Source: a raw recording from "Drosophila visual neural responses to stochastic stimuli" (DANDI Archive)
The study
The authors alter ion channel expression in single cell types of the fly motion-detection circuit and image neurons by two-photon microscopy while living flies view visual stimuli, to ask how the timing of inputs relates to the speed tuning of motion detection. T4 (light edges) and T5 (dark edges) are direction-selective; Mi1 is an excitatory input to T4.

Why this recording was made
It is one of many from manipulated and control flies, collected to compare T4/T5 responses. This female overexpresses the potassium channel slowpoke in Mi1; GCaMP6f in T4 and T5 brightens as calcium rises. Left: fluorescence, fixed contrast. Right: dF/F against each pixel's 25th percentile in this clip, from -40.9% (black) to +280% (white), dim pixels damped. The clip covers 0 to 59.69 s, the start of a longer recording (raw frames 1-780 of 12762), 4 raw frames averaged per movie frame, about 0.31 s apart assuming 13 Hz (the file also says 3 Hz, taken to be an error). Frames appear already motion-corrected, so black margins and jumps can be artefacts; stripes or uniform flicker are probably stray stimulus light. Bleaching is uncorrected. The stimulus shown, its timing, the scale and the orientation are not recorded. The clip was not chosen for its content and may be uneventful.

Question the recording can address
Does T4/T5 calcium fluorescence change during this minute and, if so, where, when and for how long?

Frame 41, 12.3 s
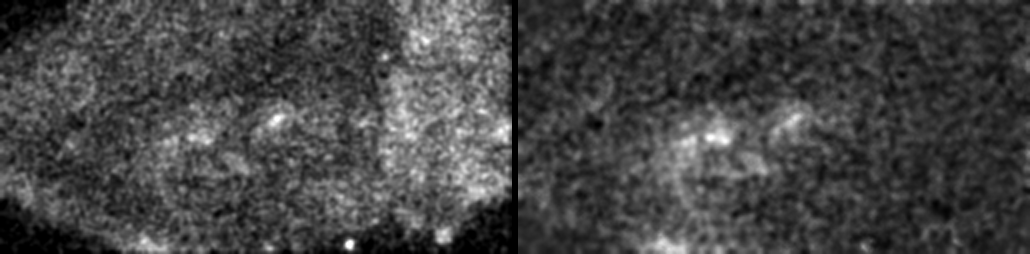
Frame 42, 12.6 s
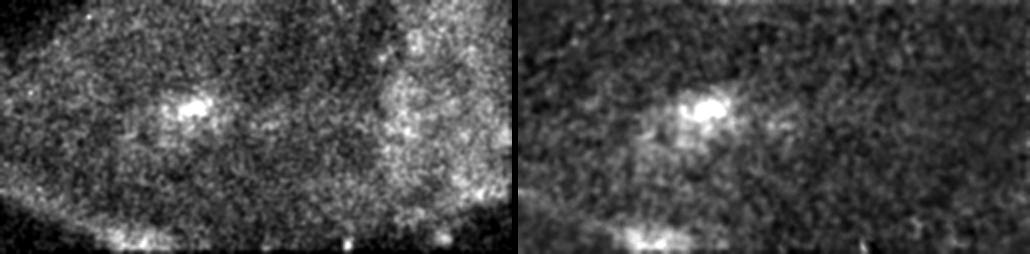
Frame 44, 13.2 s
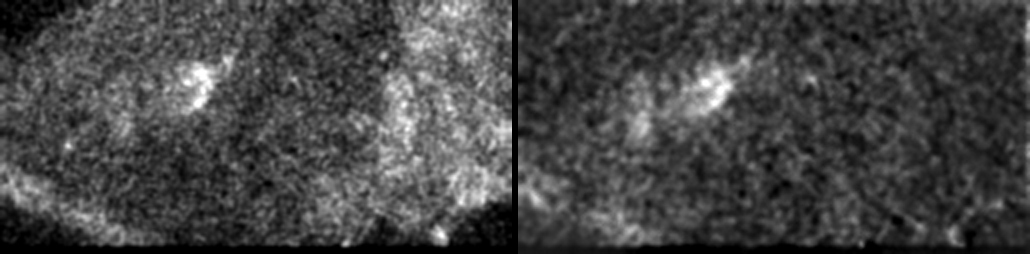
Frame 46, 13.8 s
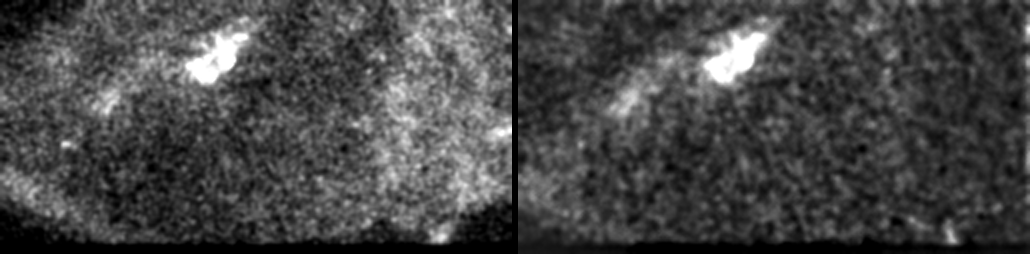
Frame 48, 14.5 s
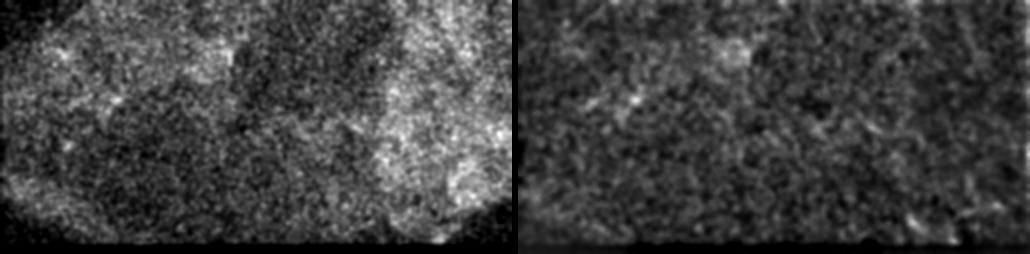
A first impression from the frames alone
The uneven sweep onsets hide a regular 12 s cycle, shifted by direction. Seen: the noted onsets are 11.1, 23.4, 32.9, 44.9 and 59.1 s, which look irregular. Matched arbor sites recur about 12.0 s apart within a direction: 11.7 and 23.7 s just inside the tissue edge, 33.8 and 45.8 s midway, 34.8 and 46.8 s near the edge. The first and fifth sweeps start 48 s apart, four cycles. Modulo 12 s, inward sweeps start at about 11.1 to 11.4 s and edgeward sweeps at about 8.9 s. Inference: a constant-length trial steps through light and dark edges in two directions. The roughly 2.3 s phase shift between directions would arise if the imaged receptive fields lie off the middle of the edge's path, reached sooner by one direction. This would explain the irregular timing without irregular firing and recover part of the missing stimulus log. The absolute period depends on the assumed 13 Hz.

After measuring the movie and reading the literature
Uneven response times hide a regular 12-second stimulus
Waves of calcium crossing the fly's motion-detecting tissue look irregularly timed, but they fit a regular 12-second series of moving light and dark edges, with waves running one way arriving about two seconds earlier in the cycle than waves running the other way, probably because the imaged patch looks to one side of the screen's middle.

The cause of the direction shift is not directly testable here: there is no stimulus log, and every clip ends at 59.69 s, before the sweeps the first reader predicted.

T4 and T5 neurons map visual space, so an edge crossing the eye should drive a travelling patch of calcium. In this fly five sweeps occur at uneven intervals. Sites active in sweeps 1 and 2 peak 12.18 s apart and in sweeps 3 and 4 12.23 s apart, in the same order; between sweeps 1 and 3 the order reverses. On separate patches the correlations are 0.98, 0.98 and -0.97, and none of 2000 shuffles matched them. The reported phases are therefore real.

Five further flies were opened. Sweeps 1 and 3 coincide in 6 of 6; sweep 2 appears in 5 of 6, sweep 4 in 4 of 6 and the truncated sweep 5 in 3 of 6. The 12 s step holds in 6 of 6 for sweeps 1-2 and 5 of 6 for 3-4, and the 1 v 3 reversal in 6 of 6 by pixel. They include two driver controls and an RNAi fly, so the timing belongs to the stimulus and not to the Mi1 manipulation. A 48 s repeat gives the best map match in 4 of 6; it fails in a fly with heavy motion and is ambiguous in another.

Background brightness alternates dark and light in 6 of 6. In 5 of 6 it adds nearly equally to dim and bright pixels, the mark of stray stimulus light, which makes trials 1 and 3 light edges and 2 and 4 dark edges.

Why does one direction arrive 2.3 s earlier in its cycle? Receptive fields to one side of mid-path would do this, and in the cleanest fly the light ramps of both directions begin and end at nearly the same phases. But light-ramp starts agree within 0.3 s in only 3 of 6 flies, and in the main fly the ramp of trial 3 begins about 2.1 s early. That measure is probably contaminated by calcium, yet it goes against the reading. Reversed slopes are also shallower than -1 (-0.52 to -0.92), so the two crossings are not exact mirror images. I put the off-centre explanation at 0.75 and unequal edge timing or path at about 0.2.

Averaging four raw frames limits timing to fractions of 0.31 s but cannot create moving, reversing sites. Edge probes and T4/T5 receptive-field maps are established (PMC8769539). The source paper could not be opened. What remains is a practical recovery of a missing log.

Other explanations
1. Irregular or spontaneous waves: sweeps 1 and 3 coincide across 6 of 6 flies. <1%.
2. Opposed edges start at different trial phases, or travel unequal paths or speeds: latencies fix only the sum of the two centre times, so they cannot exclude it. Stray-light starts agree across directions in 3 of 6 flies (rec_15983107, rec_15982191, rec_15982480) but not in the main fly; slopes shallower than -1 hint at some inequality. About 20%.
3. Direction- or cell-type-dependent response delay alone: would not reverse site order, which reverses in 6 of 6. <3%; it may add a small part.
4. Mi1 slowpoke effect: same timing and order in two driver controls and one RNAi fly. <2% as the cause; amplitude or tuning effects were not tested.
5. Motion, projection or averaging artefact: single-plane data with four raw frames averaged (0.31 s bins) cannot make moving sites or a 2.3 s shift, though it limits sub-frame values; main shifts were at most 2 px. <1%. The excerpt does matter: it truncates sweep 5 and shows one 48 s repeat only. Per-clip dF/F baseline does not set peak times.
6. Stray light mistaken for sweeps: it is diffuse and lasts many seconds; sweeps are local and brief. <1%, but it can add to weak pixels.

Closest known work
PMC8769539 (opened by keyword) is nearest: GCaMP6f in T4/T5 axon terminals, full-contrast ON and OFF edges crossing the screen at 20 deg/s in 4 or 8 directions, the four-direction set used to identify terminals, tuning plotted at receptive-field centres. Same: indicator, cells, edge probe, retinotopy. Differs: lobula plate only, pseudo-random order. Left as new: only the recovery of trial length, order and polarity for these unlabelled files, which is bookkeeping and not biology.
PMC13211874 (opened by keyword): moving edges in C2/C3, moving bars for T4/T5 tuning; no such timing analysis in the passages read.
PMC5047565 (opened by keyword): topographic T4/T5 maps to gratings; no opposite-edge latency analysis in the passages read.
PMC5582866 (abstract only): ON/OFF and direction tuning.

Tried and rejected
Main fly's stray light as a clock: mirror fit failed (rms 0.61), as it largely did in rec_15982953 (0.35) and rec_15982816 (0.32). Whole-clip site autocorrelation: 12 s peak only 0.17 in the main fly, and it also peaks at 21.5 s; long lags rest on little overlap. Quiet-pixel ramp times: inconsistent among flies, and against the reading in the main fly. Failed or contrary pairs: rec_15983107 sweep 1-4 r=-0.20, 3-5 r=+0.73 where a reversal was expected, 4-5 r=+0.44 and 1-5 46.0 s (heavy motion, 71-391 px); rec_15982191 2-3 r=-0.16 (83 px); rec_15982480 1-5 and 2-5 near 0. Final-map match at 48 s fails in rec_15983107 (0.00) and is not best in rec_15982816 (0.30 v 0.33 at 36 s). One extra burst at 38.5 s in rec_15983107, during motion. Predictions at 71, 81, 93 s: outside every clip. The near-integer 12 and 48 s weakly favour 13 Hz (inference).

